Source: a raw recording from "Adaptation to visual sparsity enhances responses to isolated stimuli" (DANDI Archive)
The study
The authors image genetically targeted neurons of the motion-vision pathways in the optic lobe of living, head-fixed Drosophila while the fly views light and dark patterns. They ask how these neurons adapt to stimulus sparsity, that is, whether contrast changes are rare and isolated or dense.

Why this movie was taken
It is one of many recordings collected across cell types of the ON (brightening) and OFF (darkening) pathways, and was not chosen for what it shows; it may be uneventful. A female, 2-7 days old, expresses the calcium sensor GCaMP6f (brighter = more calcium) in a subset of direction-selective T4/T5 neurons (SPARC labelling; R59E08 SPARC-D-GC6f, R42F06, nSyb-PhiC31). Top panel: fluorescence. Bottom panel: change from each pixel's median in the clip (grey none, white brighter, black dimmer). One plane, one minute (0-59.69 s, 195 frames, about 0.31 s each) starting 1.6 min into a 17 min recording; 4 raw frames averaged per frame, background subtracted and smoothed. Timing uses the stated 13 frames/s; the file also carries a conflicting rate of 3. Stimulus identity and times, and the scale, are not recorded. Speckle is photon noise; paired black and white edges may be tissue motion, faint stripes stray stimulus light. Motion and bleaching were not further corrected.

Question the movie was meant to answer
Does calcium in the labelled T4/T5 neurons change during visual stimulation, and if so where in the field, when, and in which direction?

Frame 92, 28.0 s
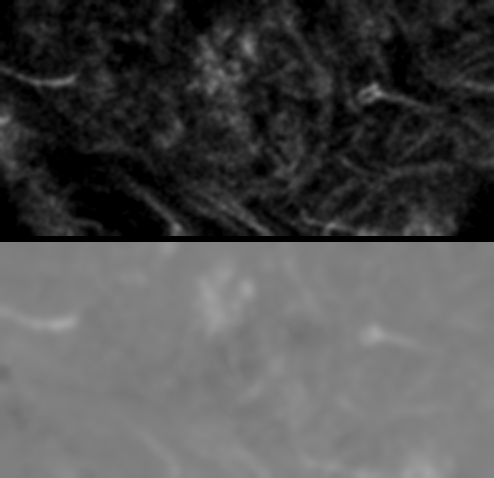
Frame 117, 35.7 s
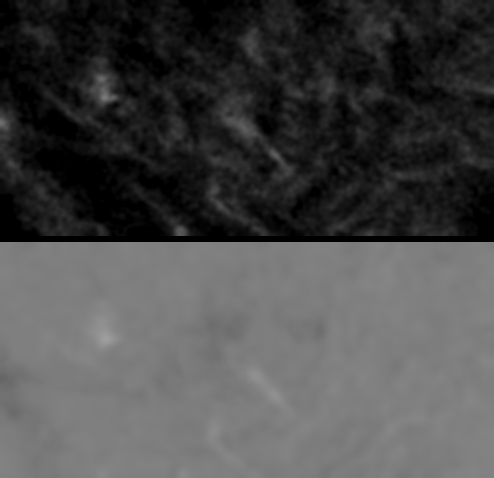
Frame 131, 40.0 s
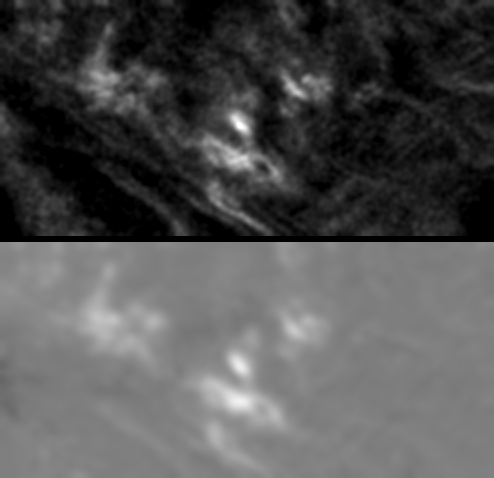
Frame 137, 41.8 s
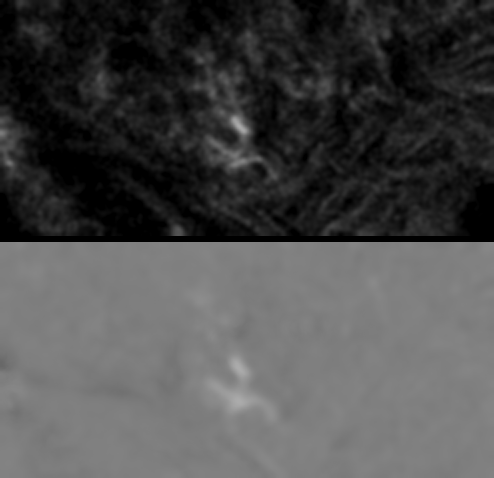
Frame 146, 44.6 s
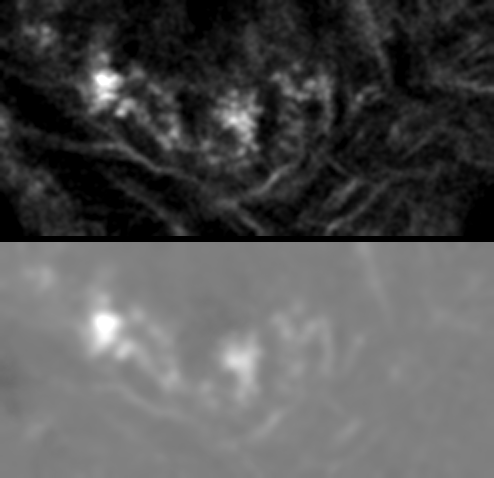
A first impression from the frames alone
One patch of neuropil is loaded in two episodes, apparently through different cells. Seen: in the fourth episode (35.7, 37.2, 39.1 s) the central patch brightens together with a kinked neurite that looks continuous with it. At 35.7 s a short segment below the patch already stands out while the patch barely does. In the first and fifth episodes (12.0, 12.9, 15.1, 47.7 s) the same place is much brighter, yet the kinked neurite is not visible and a different set of neurites is active. Known: T4/T5 terminals of different preferred directions separate into lobula plate layers, while dendrites of the subtypes intermingle in medulla layer 10 and lobula layer 1. Inference: the patch probably holds overlapping processes of at least two cells. Groups from different episodes also interleave and do not form parallel bands. Part of this field may therefore be dendritic neuropil, which weakens the earlier reading of the groups as separate layers. If so, intermingled dendrites of different tuning could be compared within a few micrometres.

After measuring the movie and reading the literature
One fly-brain spot responds in several stimulus episodes
In one fly, a small spot of motion-detecting nerve tissue lights up in several episodes with different fine patterns, which could mean overlapping branches of more than one cell, but no cell was traced and the kinked fibre beside the spot does not keep time with it.

T4 and T5 cells are the fly's first direction-selective neurons; their subtypes' dendrites intermingle. The first reader saw one patch brighten in two kinds of episode, with a kinked neurite in only one, and inferred at least two cells.

What could not be tested comes first. There is no stimulus log, stack, counterstain or tracing, so cell number, tuning and neuropil remain unknown, and no other movie gave a usable control. This is one patch in one fly, and the fourth episode occurs once.

The link between neurite and patch fails the test that could be run. During the fourth episode the patch follows a ~1 Hz rhythm, while the neurite's three parts do not match it at zero lag (-0.07, -0.13, -0.42). Two of the three match one frame later. Along visibly continuous neurites the same test gives 0.92-0.99 in 4 of 4 comparisons, so it can detect unity; but a neurite and its arbor may differ more than two lengths of neurite. The kink's own parts disagree too, suggesting several processes. The early rise of the diagonal is one frame. And the kink's lower-right limb, or a neighbour, is bright in the first and fifth episodes as well; only the diagonal is special to the fourth.

The patch itself is better supported. Its pixel pattern repeats between the first and fifth episodes (r 0.98) and is less alike in the fourth (0.87). The difference survives drift correction, rank correlation and removal of the stalk, where the unexplained part is 46% of the pattern against 21% for the repeat. The response at 7.7-10 s is nearly unrelated to the fourth (-0.06). Against this, the control residual is also reproducible, a 2 px shift raises that last value to 0.37, the ranges touch or overlap when saturated pixels are excluded, and about 70% of the pattern's variance is shared. All 6 patches active in both episodes differ more between them than between repeats, but this patch differs least; in a second group 4 of 5 agree. The reader's patch is therefore not the best example.

Overlapping processes of at least two labelled cells remain the likeliest account (about 65%); one broadly tuned cell, differently active branches, or out-of-focus light could produce much of it. Four-frame averaging limits every timing statement to 0.31 s.

Overlap of T4 dendrites as a confound in calcium imaging is known, and regions active for several directions have been mapped. The source paper was not found. What remains is one measured example of a known situation.

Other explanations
(a) One broadly or diagonally tuned cell gives most of the B/E overlap, and the neurite passes by. For: shared variance, E about half of B, neurite out of step. Against: reproducible residual, A-E near 0. About 20% as sole account of the patch; about 45% for the B/E overlap alone.
(b) One cell with different branches active in different episodes. Would give A, Eoff and E different patterns; not separable here. Included in (a).
(c) Out-of-focus light from neighbours. One plane with axial blur mixes processes at different depths and could produce an apparently shared patch; about 12% as sole cause.
(d) Drift, saturation, display. Drift at most 0.45 px in rest frames; E unsaturated, B 7% and G 4% of samples. About 3%.
(e) The kinked neurite is a patch cell with calcium filtered or delayed along it. For: spatial continuity. Against: 4 of 4 comparisons along continuous neurites are synchronous, though these are neurites, not neurite-to-arbor pairs. About 20%.
(f) Dendritic neuropil versus lobula plate terminals: cannot tell; the record says only 'T4T5'.

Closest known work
Nearest: PMC13096777 (opened): four T4 subtypes form a dense overlapping dendritic mesh, and GCaMP was restricted to T4b/c to avoid confounding signals from overlapping dendrites. Same: overlap mixes calcium signals. Differs: avoided, not measured within a patch. Left as new: one measured patch whose pixel pattern changes between episodes; no new principle.
PMC5047565 (opened): lobula plate regions active for both a diagonal and adjacent cardinal directions. Same: one region, several directions. Differs: known stimuli, regional maps of terminals, no neurites.
PMC8769539 (opened): spread tuning within layers A and B; supports rival (a).
PMC5582866 (opened): dendrite locations and four sharp preferred directions; its four narrow peaks speak against rival (a).
PMC8371135 (opened): background. PMC7240302, PMC13557502 and PMC12724164: search openings only.

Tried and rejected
Drift, saturation as sole cause, monotonic gain and stalk contamination do not remove the E difference. Neurite and patch as one synchronous unit: not supported, with a positive control. Phase differences between episodes: unusable without stimulus phase. Mi1 as control: unusable.
Could processing make it? Four-frame averaging gives 0.31 s per frame, so delays within a frame and true phase are lost, and a 1 Hz rhythm is sampled only 3.25 times per cycle; a one-frame lag is the resolution limit. Smoothing (1 px) can blur neighbouring neurites together but acts equally in all episodes, so it does not create a B/E difference. One plane projects axial blur. The one-minute excerpt has E once; the full 17 minutes could give repeats. Median subtraction affects only the bottom panel, which was not measured.

